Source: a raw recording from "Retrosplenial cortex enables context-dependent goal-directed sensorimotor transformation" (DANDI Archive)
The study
Thirsty head-fixed mice learn to lick for water within 1 s of a 3 ms deflection of one whisker, but only while one of two background noises plays (they alternate every 20 trials); licking after a tone is always rewarded. The authors ask how context changes the flow of cortical activity from sensation to movement.

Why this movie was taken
One of many task recordings, not chosen for what it shows. Awake mouse, widefield fluorescence of left dorsal cortex through the cleared skull; single cells not resolved. GCaMP6f in layer 2/3 excitatory neurons (line inferred): brighter means more population calcium, but blood volume also alters brightness. One dF/F panel, each pixel's 25th percentile subtracted, -2.0% (black) to +5.2% (white); no haemodynamic, motion or bleaching correction. Anterior right, lateral up, midline along the bottom; top right corner is outside the brain. Pixels 27.8 µm before 2x enlargement; 200 frames, 0-29.85 s, each averaging 15 raw frames (about 0.15 s). Brown noise (whisker not rewarded). Whisker deflections: 2.9 s (no lick), 15.9 s (first lick ~16.5 s, no water), 24.3 s (no lick). Other movements not listed. Approximate atlas positions (x from left, y from top, %): whisker S1 (36,42), whisker S2 (34,26), auditory (26,18), tongue/jaw S1 (61,41), tongue/jaw M1 (74,52), anterolateral motor (80,66), whisker M1/M2 (70,81), retrosplenial (43,90).

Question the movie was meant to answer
Does cortical fluorescence change around whisker deflections or licking in this context, and if so where and when?

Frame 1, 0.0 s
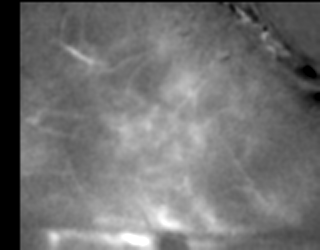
The layer 2/3 excitatory neurons of this mouse's left dorsal cortex report their pooled calcium through GCaMP6f, so each patch of signal sums the spiking and local neuropil of many cells. From other work, a whisker deflection reaches whisker S1 and S2 through brainstem and thalamus within tens of milliseconds, then spreads to whisker motor cortex; if the mouse decides to lick, tongue/jaw and anterolateral motor areas follow. Here brown noise signals that the whisker earns nothing, so the test is whether the sensory response stays while the path to licking is held back. At about 0.15 s per frame, the order of those first steps will be largely blurred together.

No deflection has come yet, and the cortex is already active rather than silent. The somatosensory areas, from whisker S1 toward the tongue/jaw region, stand modestly and patchily above their own low baseline, while much of the frontal motor cortex is quieter. The medial cortex near retrosplenial is brightest, but this may be blood or brain movement more than calcium: vessels stand out there as sharp lines and the midline strip, probably the large sinus, shines with them. In a GFP control mouse doing this task, the same strip and medial vessels brighten when the mouse responds, with no calcium sensor present.

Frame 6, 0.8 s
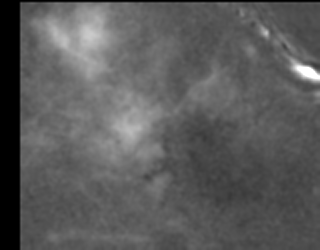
The cortex moves through spontaneous states well before the first deflection. Neurons in the posterolateral cortex, at and behind the approximate auditory area, switch on together by 0.3 s. The posterior part rises first and a second, more anterior lobe is strongest around 0.5-0.6 s; both are fading by 0.8 s. No stimulus is listed here, so a sound, perhaps one the mouse made itself, or spontaneous activity could be the cause. The two lobes may be separate auditory fields.

Over the same period, somatosensory cortex peaks at 0.3 s, including territory medial to whisker S1, then retreats to a focus near whisker S1, while frontal motor cortex sinks toward baseline. This probably reflects the end of a brief aroused or moving episode, though no behaviour is recorded. The medial signal near retrosplenial drops by over a third in the first 0.15 s, from about 3.3% to 2.0%, then fades gradually and is nearly gone by 0.8 s. The brain's edge flips from dark to bright during the first drop, so brain movement probably contributed to that early medial brightness; the slow remainder could be blood or calcium.

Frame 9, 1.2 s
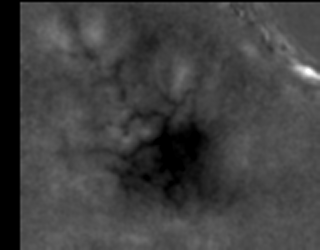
Blood supply is now catching up with the earlier burst of activity. Between 0.9 and 1.2 s a patch medial and anterior to whisker S1, probably limb somatosensory cortex, falls to the bottom of the range, and branching vessels darken with it, first beside the patch, then out toward whisker S1 and auditory cortex. Such vessel-shaped darkening points to widening surface arteries, whose added haemoglobin absorbs excitation and emitted light. In other cortical work, active neurons and astrocytes prompt arterioles to dilate within about a second, and dilation travels upstream along the vessel wall; the delay after the 0.3 s somatosensory peak fits this. Falling neuronal activity may contribute, but would not by itself draw vessels.

The auditory lobes and whisker S1 focus keep fading, the latter now cut into pieces by dark vessels, so its true calcium decline is uncertain. The decline near motor cortex that I attributed at 0.8 s to waning arousal may partly have been the start of this blood response.

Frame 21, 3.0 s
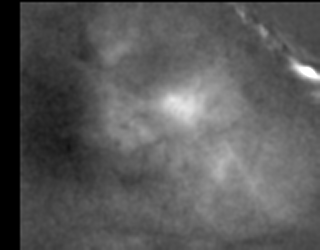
A new burst of cortical activity begins before the whisker moves, so the deflection at 2.9 s lands on an already active brain. Cells near tongue/jaw S1 and in anterior frontal cortex rise together at 2.1 s, then fade by 2.4 s. By 2.7 s a stronger pair lights up: somatosensory cortex between whisker and tongue/jaw S1, and frontal cortex between the anterolateral and whisker motor areas. By 2.85 s the somatosensory focus has shifted medially and anteriorly, nearer tongue/jaw S1. This sensory-motor pairing probably accompanies unlisted face or body movement.

At 3.0 s, in the first frame wholly after the deflection, neurons of whisker S1 and S2 step up by about 1.5% from near or below baseline, with a small patch of gain centred on whisker S1. This fits a touch response. Tongue/jaw S1 rises almost as much, however, and the brain's edge brightens in the same frame, so the continuing burst, movement or brain shift could supply part of it. The frontal focus is no weaker but has become broader.

The earlier vascular response peaks around 1.5 s and largely clears by 2.7 s. Vessels near the auditory cortex darken about 1 s after its lobes peaked, supporting delayed dilation, though rising calcium may now mask remaining blood absorption.

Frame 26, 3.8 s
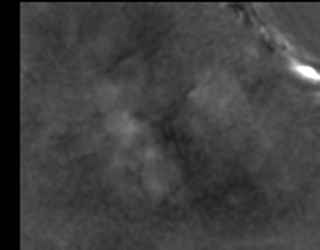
The burst turns into a brief, broad activation of sensory and motor cortex, then contracts into somatosensory cortex. At 3.1 s, about 0.2 s after the deflection, neurons from whisker S1 through tongue/jaw S1 into frontal motor cortex are raised together. Whisker S1 reaches its peak of this episode, about 2.5%, but the gain since the previous frame is greatest in limb territory medial to it, so any touch response is now buried in the ongoing burst or a deflection-triggered movement. Sharp vessel lines and a midline flash suggest brain motion in that frame.

Frontal signal falls from 3.3 s, while activity concentrates along the medial edge of whisker S1 and in a more medial, anterior field, probably limb or trunk S1, lasting through 3.5 s. This late body-territory focus fits feedback from a body movement. The motor rise is not sustained, consistent with no lick.

By 3.8 s only weak remnants persist. Darkening between the body and tongue/jaw fields, with vessel-like lines, suggests that the delayed blood response is starting again and hastening the apparent decline.

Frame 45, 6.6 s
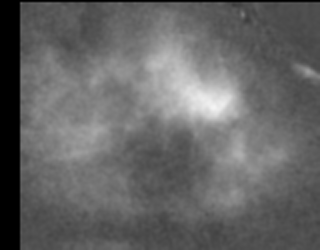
The blood response to the earlier burst peaks and clears, and a run of unprompted activations follows, ending in strong orofacial activity. By 4.2-4.4 s probable limb cortex, medial to whisker S1, falls to the bottom of the range, about 1 s after the burst, much as in the first episode. It recovers by 5.1 s as vessels turn from dark to bright lines; arteries are probably narrowing again, so part of the broad brightening through 5.7 s may be reduced absorption.

Neurons near tongue/jaw S1 and the anterolateral motor area go quiet by 4.5 s, then flare as a compact pair at 4.65-4.95 s and again, more diffusely, at 5.25-5.55 s. At 5.85-6.0 s a compact focus switches on in whisker S1 itself, rising by over 1% in one frame while the orofacial pair dims. No deflection is due, so self-generated whisking or contact is probable. From 6.15 s the orofacial sensory and frontal fields join it. By 6.6 s tongue/jaw S1 and cortex lateral to it brighten sharply in a smooth, non-vascular patch, with limb cortex left low. An unlisted jaw, tongue or face movement is probable; orofacial activation alone therefore cannot mark a whisker-triggered lick.

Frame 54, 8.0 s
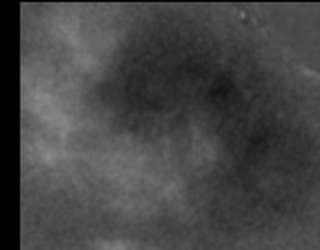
The orofacial burst passes forward into frontal motor cortex, then collapses together. Tongue/jaw S1 stays active while its posterior, lateral extension fades by 6.9 s, and neurons near the anterolateral motor area strengthen by 7.0 s. At 7.2 s activity spans tongue/jaw S1, anterolateral and whisker motor cortex, a band into probable limb S1 and a patch near whisker S2. Frontal cortex peaking after sensory cortex, with no deflection due, fits an unlisted face or body movement feeding back through these loops; it does not prove direct transmission.

By 7.5 s the sensory and motor signals have dropped steeply, probably because firing stopped and calcium cleared. As they fall, an elongated patch beside the auditory area switches on at 7.65 s and fades over the next 0.5 s, cause unknown. Darkening then follows roughly the order of activation: whisker S1 and its anterior, lateral border, then tongue/jaw S1 and frontal motor cortex by 7.8-8.0 s, about 1 s after each was active. That lag favours a blood-volume response again. The darkness is smooth rather than vessel-shaped, but a GFP control mouse also shows broad, mostly smooth darkening over these areas, so smoothness alone cannot tell blood from reduced firing. Medial cortex remains modestly raised.

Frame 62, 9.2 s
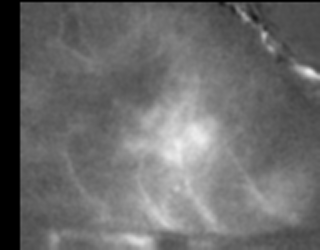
Cortex moves from quiet into a whisker-like pattern and then a body-movement pattern, with no deflection due. By 8.1 s most of the dark anterior field has rebounded, and whisker S1 largely follows by 8.4 s. Tongue/jaw S1 recovers by about 1.2% within one frame, faster than almost any brightening in a GFP control, so renewed calcium probably adds to vessels re-narrowing.

At 8.4 s neurons around whisker S2 and in whisker motor cortex brighten together, with a weaker tail reaching across whisker S1. They fade by 8.6 s, then return at 8.7-8.9 s as a band running from near whisker S2, along the anterior edge of whisker S1, into whisker motor cortex. Self-generated whisking could explain this, though whisker movement is not measured.

From 9.0 s activity concentrates in probable limb S1, medial to tongue/jaw S1, with a weaker frontal partner. By 9.2 s the limb field is intense and the whisker S2 focus is gone. The brain's edge, midline and vessels flash too, so the brain is probably shifting, consistent with body movement; this may exaggerate the broad brightening, but not easily create the smooth limb focus.

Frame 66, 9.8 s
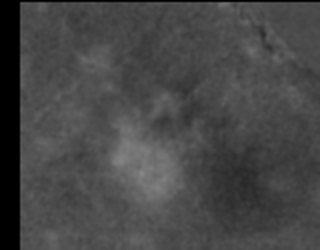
Limb-related activity outlasts the brain movement and drifts backward and medially as it fades. At 9.3-9.4 s neurons spread from the probable limb field, medial to tongue/jaw S1, into territory behind and closer to the midline, perhaps hindlimb or trunk S1. The brain's edge flips from bright to dark at 9.3 s and is nearly settled by 9.4 s while this smooth focus stays strong, which supports real calcium over a motion artefact. The shift could reflect feedback from successive body parts, though faster decay of the anterior part would look similar.

Frontal cortex quiets first: its weak partner fades by 9.3 s, and the motor territory between it and the limb field sinks lowest by 9.8 s. That area was only modestly raised and darkens smoothly, so reduced firing and blood volume cannot be separated. Small dark patches on the lateral side of the former focus may be an early vascular response, hastening its apparent decline.

A small posterolateral patch near auditory cortex and whisker S2 stands out at 9.4 s and lingers weakly; its cause is unknown.

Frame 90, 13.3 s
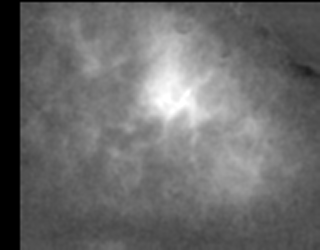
The cortex runs through two unprompted orofacial bursts separated by a reset, all before the second deflection. First, probable limb S1 falls toward the bottom of the range at 10.4 s, about 1.2 s after its own peak. That repeats the earlier lag and favours delayed vessel dilation, and it mostly recovers by 10.9 s.

At 11.1 s neurons lateral to whisker and tongue/jaw S1 and near the anterolateral motor area switch on together, and by 11.6-11.7 s the pair has grown into strong tongue/jaw S1 and frontal activity, with no listed lick. It collapses by 12.2 s. An elongated patch near auditory cortex, lit from 11.7 s while the pair is still active, outlasts it to about 12.6 s, cause unknown. At 12.45 s a compact spot flashes medial to whisker S1, probably in hindlimb or trunk S1. At 12.8 s the field lateral to tongue/jaw S1 and a small frontal spot are low, while whisker motor cortex and posterior cortex are modestly raised.

At 13.3 s a stronger focus spans cortex between whisker and tongue/jaw S1 and spreads laterally, with a weaker frontal partner. Facial movement is probable. Bright vessel lines, already present at 12.8 s, suggest that vessel narrowing or brain displacement inflates the detail, but the smooth focus is probably calcium.

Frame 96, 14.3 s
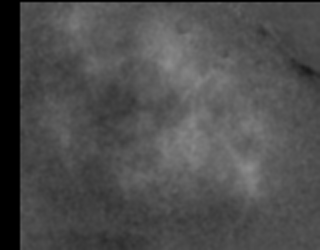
The orofacial burst breaks up into separate, brief sensory and motor activations, so probably one movement gives way to several smaller ones. By 13.7 s the strong focus splits: neurons lateral to tongue/jaw S1 stay active, while a second field emerges medially, probably limb S1, and cortex between the anterolateral and whisker motor areas remains raised. A small frontal spot near tongue/jaw M1 and the anterolateral area appears at 13.5 s, drops, returns at 13.8 s, weakens and partly returns at 14.1 s, when the lateral sensory field also recovers. Such pulses could accompany repeated jaw or face movements, though none is recorded.

Whisker S1 darkens smoothly from 13.7 s, and by 14.0 s this reaches the former focus. Vessel lines nearby are still bright, and part rebounds within 0.15 s, so reduced firing or waning calcium explains it better than dilation. By 14.3 s, about 1 s after the peak, deeper darkening and fading vessel lines suggest blood volume is joining in. A small active remnant persists beside the anterolateral motor area, while whisker motor cortex is back at baseline.

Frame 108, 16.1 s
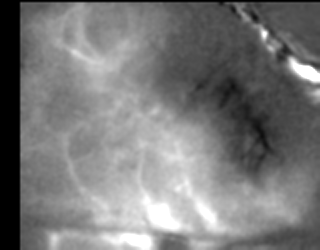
The cortex completes a strong orofacial burst, then responds in whisker cortex at the second deflection before a body-movement-like state overtakes it. From 14.4 s neurons beside tongue/jaw S1 and between tongue/jaw M1 and the anterolateral motor area rise together while whisker S1 stays low. The pair lasts through 15.2 s, narrowing on the sensory side, and collapses by 15.5 s, without a listed lick; sustained jaw or tongue movement is probable. The field lateral to tongue/jaw S1 briefly revives at 15.6 s.

By 15.8 s a field near whisker S2, probable limb S1 and posterior cortex have already brightened. In the frame starting at 15.9 s whisker S1 and S2 gain about 0.7-0.8%, while limb, retrosplenial and midline signals barely change: a selective rise that fits touch. Cortex around and lateral to tongue/jaw S1 falls by about 1% or more in the same step. In mice trained to delay licking, whisker input is followed by brief orofacial suppression (PMC8285666), but here the fall had begun before the deflection. At 16.1 s whisker S1 and S2 reach about 3%, yet flashing vessels, midline and brain edge point to brain movement, and medial cortex brightens still more.

Branching vessels across the former orofacial fields darken from 15.5 s and deepen by 16.1 s, favouring delayed dilation. This could hide motor calcium preceding the lick at about 16.5 s.

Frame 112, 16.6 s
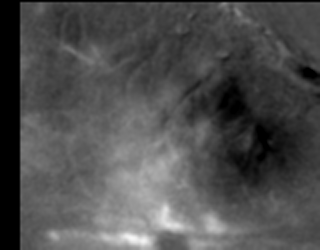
Limb-related activity peaks and fades, and the first lick arrives without visible activation of the orofacial cortex. At 16.2 s, about 0.3 s after the deflection, neurons in probable limb S1, medial to tongue/jaw S1, form a smooth focus that outshines whisker S1. That field was already rising by 15.8 s, so an ongoing body movement is likelier than a touch response, though the deflection may have added to it. By 16.4 s the focus breaks up, and by 16.6 s a weaker remnant lies behind it and nearer the midline, as after the 9.2 s limb burst. Whisker S1, S2 and whisker motor cortex, all near 3% at 16.1 s, fall below 1% by 16.6 s.

Through the lick at about 16.5 s, tongue/jaw S1's anterior border and cortex from tongue/jaw M1 toward the anterolateral motor area keep darkening. This comes 1.0-1.5 s after the orofacial pair was active and includes branching vessels, so dilation probably masks lick-related calcium; the movie cannot show that firing was absent. The brilliant midline strip and medial vessels match those of a GFP control mouse, so they are blood or movement rather than calcium, and the displaced brain edge suggests movement continues.

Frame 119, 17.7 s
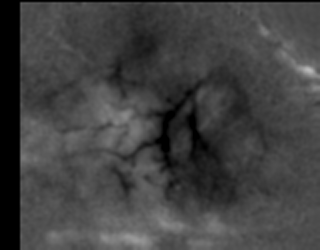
Body-related activity revives after the lick and gives way to the strongest whisker S1 activation so far, before a strong blood response cuts across both. The body remnant brightens by 16.8 s, probably in hindlimb or trunk S1. By 17.0-17.1 s neurons in whisker S1, behind it and toward auditory cortex are raised too, and at 17.25 s whisker S1 and the cortex just behind it peak at about 4-5%. By 17.4 s they and the medial body field form two foci. This comes more than 1 s after the deflection, too late for a direct touch response; whisking or body movement after the unrewarded lick is likelier. The brain edge flips at 17.0 s, so motion may exaggerate the spread, though the focus is smooth.

Motor cortex recovers gradually from its dark state, with no distinct lick-related focus. Meanwhile vessels darken around tongue/jaw S1, then along trunks between the whisker and body fields, and by 17.7 s into finer branches within whisker S1. Dilation about 1-1.5 s after the 16.2 s limb peak is probable, hastening the apparent decline.

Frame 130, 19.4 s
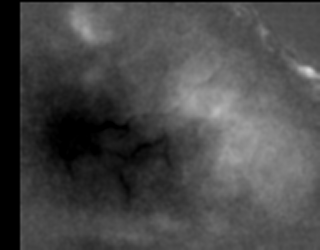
The blood response to the post-lick activity peaks and then retreats, and a new orofacial activation follows. By 18.3 s probable limb S1 and neighbouring body cortex sit at the bottom of the range, and dark vessel trunks run back through whisker S1, about 1 s after those areas were active. The anterior branches clear by 19.1 s, fitting arteries that narrow again.

A small patch of whisker S1 neurons brightens at 18.6-18.8 s and weakens by 19.1 s. No deflection is due, so whisking, self-generated contact or spontaneous activity is probable.

From 19.1 s neurons at tongue/jaw S1 and in frontal cortex from tongue/jaw M1 to the anterolateral area rise together, strengthening by 19.4 s, probably with a jaw or face movement. Vessel clearing may contribute, but the foci are smooth and continue to brighten. A patch near auditory cortex joins at 19.4 s, cause unknown.

Cortex behind whisker S1 meanwhile darkens smoothly as vessels elsewhere recover; reduced firing or lingering blood volume could explain this.

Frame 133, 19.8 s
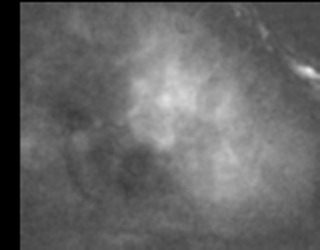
Activity shifts from an orofacial pattern toward a whisker-like one, with no deflection due. By 19.5 s neurons between tongue/jaw and whisker S1 form a sharp focus behind the 19.4 s one. It peaks at 19.6 s with a small second spot in anterior whisker S1, then dims by 19.8 s as activity spreads laterally and medially, toward probable limb S1. The frontal partner meanwhile moves medially, from tongue/jaw M1 toward whisker motor cortex. In other mouse work, sensory and motor maps are linked body part by body part, so this matched shift probably reflects a movement recruiting whiskers or neighbouring face. The brain edge stays still, which argues against a motion artefact.

Cortex behind whisker S1 rebounds from its floor within about 0.4 s while the dark vessels fade. Arteries are probably narrowing again, but smooth recovery that fast suggests renewed calcium contributes, so lingering blood alone is a weaker explanation for the 19.4 s darkness. The auditory-side patch lasts through 19.5 s, then fades.

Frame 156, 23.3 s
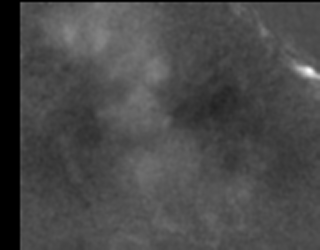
The cortex passes through a string of small, separate activations, with no deflection due, then sinks into a quieter state. By 20.4 s the orofacial-to-whisker burst breaks into weak foci lateral and medial to tongue/jaw S1 and in whisker S1, the last persisting to about 21.0 s. Around 20.9-21.0 s the former focus between whisker and tongue/jaw S1 lies below its baseline, by up to about 0.9% along a sharp, vessel-like dark line. That is about 1.2-1.4 s after its 19.6 s peak, again favouring delayed dilation.

Neurons then brighten together at 21.6 s in anterolateral motor cortex, lateral to tongue/jaw S1, in anterior whisker S1 and in a medial field, probably trunk or hindlimb S1. Combined face and body movement is probable, without a listed lick. At 22.35 s the lateral orofacial and anterolateral pair flickers again, and at 22.5-22.95 s a compact field just medial to tongue/jaw S1, probably forelimb S1, brightens and fades.

By 23.3 s tongue/jaw S1 and the adjoining motor border are smoothly dark, so reduced firing and blood volume cannot be separated. Posterolateral cortex near the auditory area, a strip through anterior whisker S1 and a weak medial field stay modestly raised, cause unknown.

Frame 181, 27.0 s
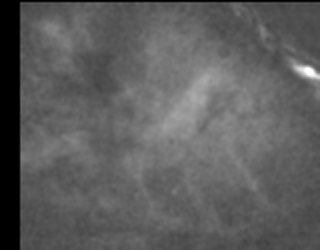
The third deflection gives the least contaminated candidate whisker response of the movie, without a motor sequel. First, at 23.4-23.7 s, neurons lateral to tongue/jaw S1 and in anterolateral motor cortex form a strong pair, about 2% each, with no listed lick; probably a face or jaw movement. It collapses by 23.9-24.0 s, leaving a weak field medial to tongue/jaw S1, while whisker S1 is low. In the frame starting at 24.3 s whisker S1 rises from 0.6% to 1.4%, and at 24.45 s it peaks near 1.9% as a smooth focus, with whisker S2 up more weakly, while the midline and brain edge stay steady. The activity extends well behind whisker S1 and a slight rise precedes 24.3 s, so spontaneous activity remains possible. Anterolateral and tongue/jaw motor cortex are then low, consistent with no lick, but one trial cannot show that context blocked transmission.

At 25.2 s whisker S1's lateral and anterior margin is smoothly dark; reduced firing and delayed dilation could both contribute. Tongue/jaw S1 activity from 26.1 s, held at about 3% through 26.9 s with weaker frontal activation, is too late for touch; facial movement is probable. Vessel narrowing probably sharpens the bright branches, since the brain edge barely moves, but the smoother band at 27.0 s supports calcium.

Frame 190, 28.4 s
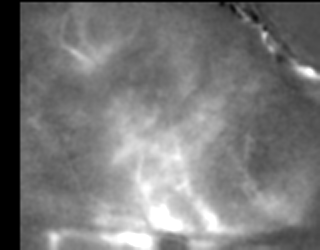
The orofacial burst ends, and a probable body movement recruits medial somatosensory cortex, too long after the 24.3 s deflection to be a touch response. By 27.4 s the single band has become two weak foci, in whisker S1 and near tongue/jaw S1. The whisker focus outlasts the orofacial one but is also fading by 27.6 s.

A vessel line anterior to tongue/jaw S1 darkens from 27.3 s, and by 27.9 s smooth darkness covers lateral tongue/jaw cortex and adjoining motor cortex, about 1 s after the sustained orofacial activity ended. Delayed dilation is probable, but much of the sensory patch rebounds by 28.2 s, so a dip in firing probably contributes.

At 28.05 s neurons medial to whisker S1, probably trunk or limb S1, form a smooth focus, and it strengthens at 28.2 s. The brain's lateral edge already flickers then, so the body or head is probably moving, but the midline and vessels have not flared at 28.05 s, which favours real calcium in the focus. By 28.4 s vessels near the midline and the midline strip flare strongly, so brain motion, perhaps with blood-volume change, exaggerates the activation there.

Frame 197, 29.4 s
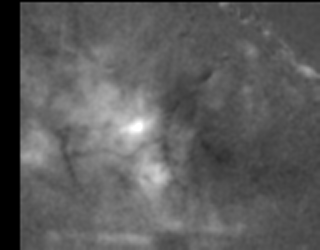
Limb-related activity moves forward, then back toward the midline, and gives way to whisker-area activity, about 5 s after the last deflection and so unrelated to touch. The burst had begun medial to whisker S1, but by 28.7 s neurons in probable forelimb S1, medial to tongue/jaw S1, are strongest; by 28.8-29.1 s the peak lies in probable hindlimb or trunk S1. Its second half resembles the backward drift near 9.2 and 16.2 s, so body parts moving in sequence is a guess, though the start does not follow that order. This focus grows while the midline flare fades, supporting calcium here and motion or blood there.

By 28.95 s activity extends strongly into whisker S1, about 3.4%, and behind it. A compact focus at its medial edge sharpens at 29.3 s and persists at 29.4 s, while the body focus fades. The brain edge is still shifting, but the focus holds its place across these frames. Self-generated whisking could explain it.

Whisker motor cortex loses its early signal, and the frontal field darkens smoothly, so reduced firing and blood volume remain inseparable. Fine vessels darkening between the two foci by 29.4 s suggest dilation is beginning, hastening the body field's apparent decline.

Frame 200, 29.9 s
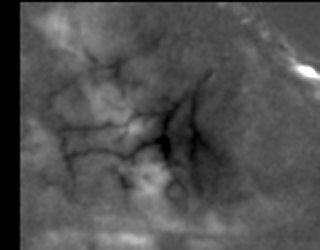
Blood flow now responds to the body-movement burst, and its absorption cuts across neurons that are still active. Dark trunks deepen steadily from 29.6 to 29.9 s beside probable forelimb S1, about 1 s after that field peaked, and spread through branches across whisker S1 and finally toward whisker S2. The brain edge jumps at 29.6 s and then changes little while the vessels keep darkening, so dilation explains this better than motion.

The whisker S1 focus fades from 29.4 s, before the vessels are darkest, so calcium is probably falling too. The probable hindlimb or trunk field, which was fading at 29.4 s, revives through 29.7 s and dims only by 29.9 s, fitting renewed movement. Cortex posterior and lateral to the auditory area brightens at 29.7 s, cause unknown.

Overall, unprompted activity and blood responses outweigh task signals. Whisker S1 and S2 rose within about 0.2 s of all three deflections, but only at 24.3 s was the brain still and the surrounding cortex quiet enough for a fair candidate touch response, and no distinct lick activation appears.

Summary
Layer 2/3 excitatory neurons across left dorsal cortex switch on in brief, regional groups, and active regions are often followed about 1-1.5 s later by darkening. Where that darkening draws branching vessels, widening arteries are the probable cause; smooth darkening is ambiguous, since a GFP control mouse shows it too.

Most activity has no listed trigger. Somatosensory activity peaks at 0.3 s, and a sensory-motor burst starts at 2.7 s, before the first deflection. Orofacial neurons, often with frontal partners, are active at 4.8, 5.5, 6.5-7.2, 11.1-11.8, 13.3, 14.4-15.3, 19.2-19.8, 23.4-23.7 and 26.1-26.9 s, probably with facial movements. Probable limb or trunk neurons are active at 9.0-9.4, 16.2 and 28.1-29.1 s. Whisker areas brighten without a deflection at 5.9-6.0, 8.4-8.9, 17.1-17.4 (the strongest whisker S1 signal of the movie) and 29.0-29.4 s, perhaps during whisking.

Blood responses are strongest near 1.5, 4.3, 10.4, 16.1-16.6, 18.3 and 29.9 s, where they can hide or shorten calcium signals. Flashes along the midline and medial vessels resemble those of the GFP control and are probably blood or brain movement.

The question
The movie answers this partly. Whisker S1 and S2 rise within about 0.2 s of all three deflections. At 3.0 s they step up by about 1.5%, but on top of an ongoing burst and with brain movement. At 15.9 s they gain 0.7-0.8% while medial cortex does not change; from 16.1 s brain movement and limb activity swamp the field. At 24.3-24.5 s whisker S1 goes from 0.6% to 1.9% while the brain looks steady and frontal motor cortex stays low. Over nine deflections, in this and three other GCaMP recordings of the task, whisker S1 rises by about 1% on average, more than at random moments, so touch probably contributes. Single trials are not conclusive, because equally large rises occur without a deflection.

Around the lick at about 16.5 s, tongue/jaw and anterolateral cortex darken (16.1-16.6 s). Dilation probably masks calcium there, so absent firing cannot be concluded. Three trials, without the rewarded context for comparison, cannot show whether context gates transmission.

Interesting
1. Orofacial cortex falls as whisker cortex rises at the second deflection (15.9 s). In another recording of this mouse, orofacial and anterolateral signal dropped from about 2% to 0.2% within one frame of a deflection. Other work found brief orofacial suppression after whisker input in mice trained to delay licking (PMC8285666). The fall here is certain, its link to touch a guess, because it began slightly before the deflection and orofacial cortex rose at the first one. Test by averaging many trials with jaw video and blood correction.

2. Orofacial sensory and frontal fields often brighten together without a listed lick (4.8, 7.2, 11.6, 14.6-15.2, 19.4, 23.7 s). They may represent chewing, grooming or sub-threshold jaw movements. The pairing is fairly certain, its meaning not. Test with jaw video or muscle recording, then silence either field to see whether the other still activates.

3. Vessel darkening repeatedly trails nearby activity by 1-1.5 s, and at 29.6-29.9 s spreads from trunks near forelimb S1 into whisker S1. In awake mice, dilation travels upstream along pial arteries at about 1 mm/s (PMC7481125), so one area's activity could distort another's signal. Dilation is probable; its conducted spread is less certain. Test with isosbestic or reflectance imaging and direct vessel-diameter measurements.

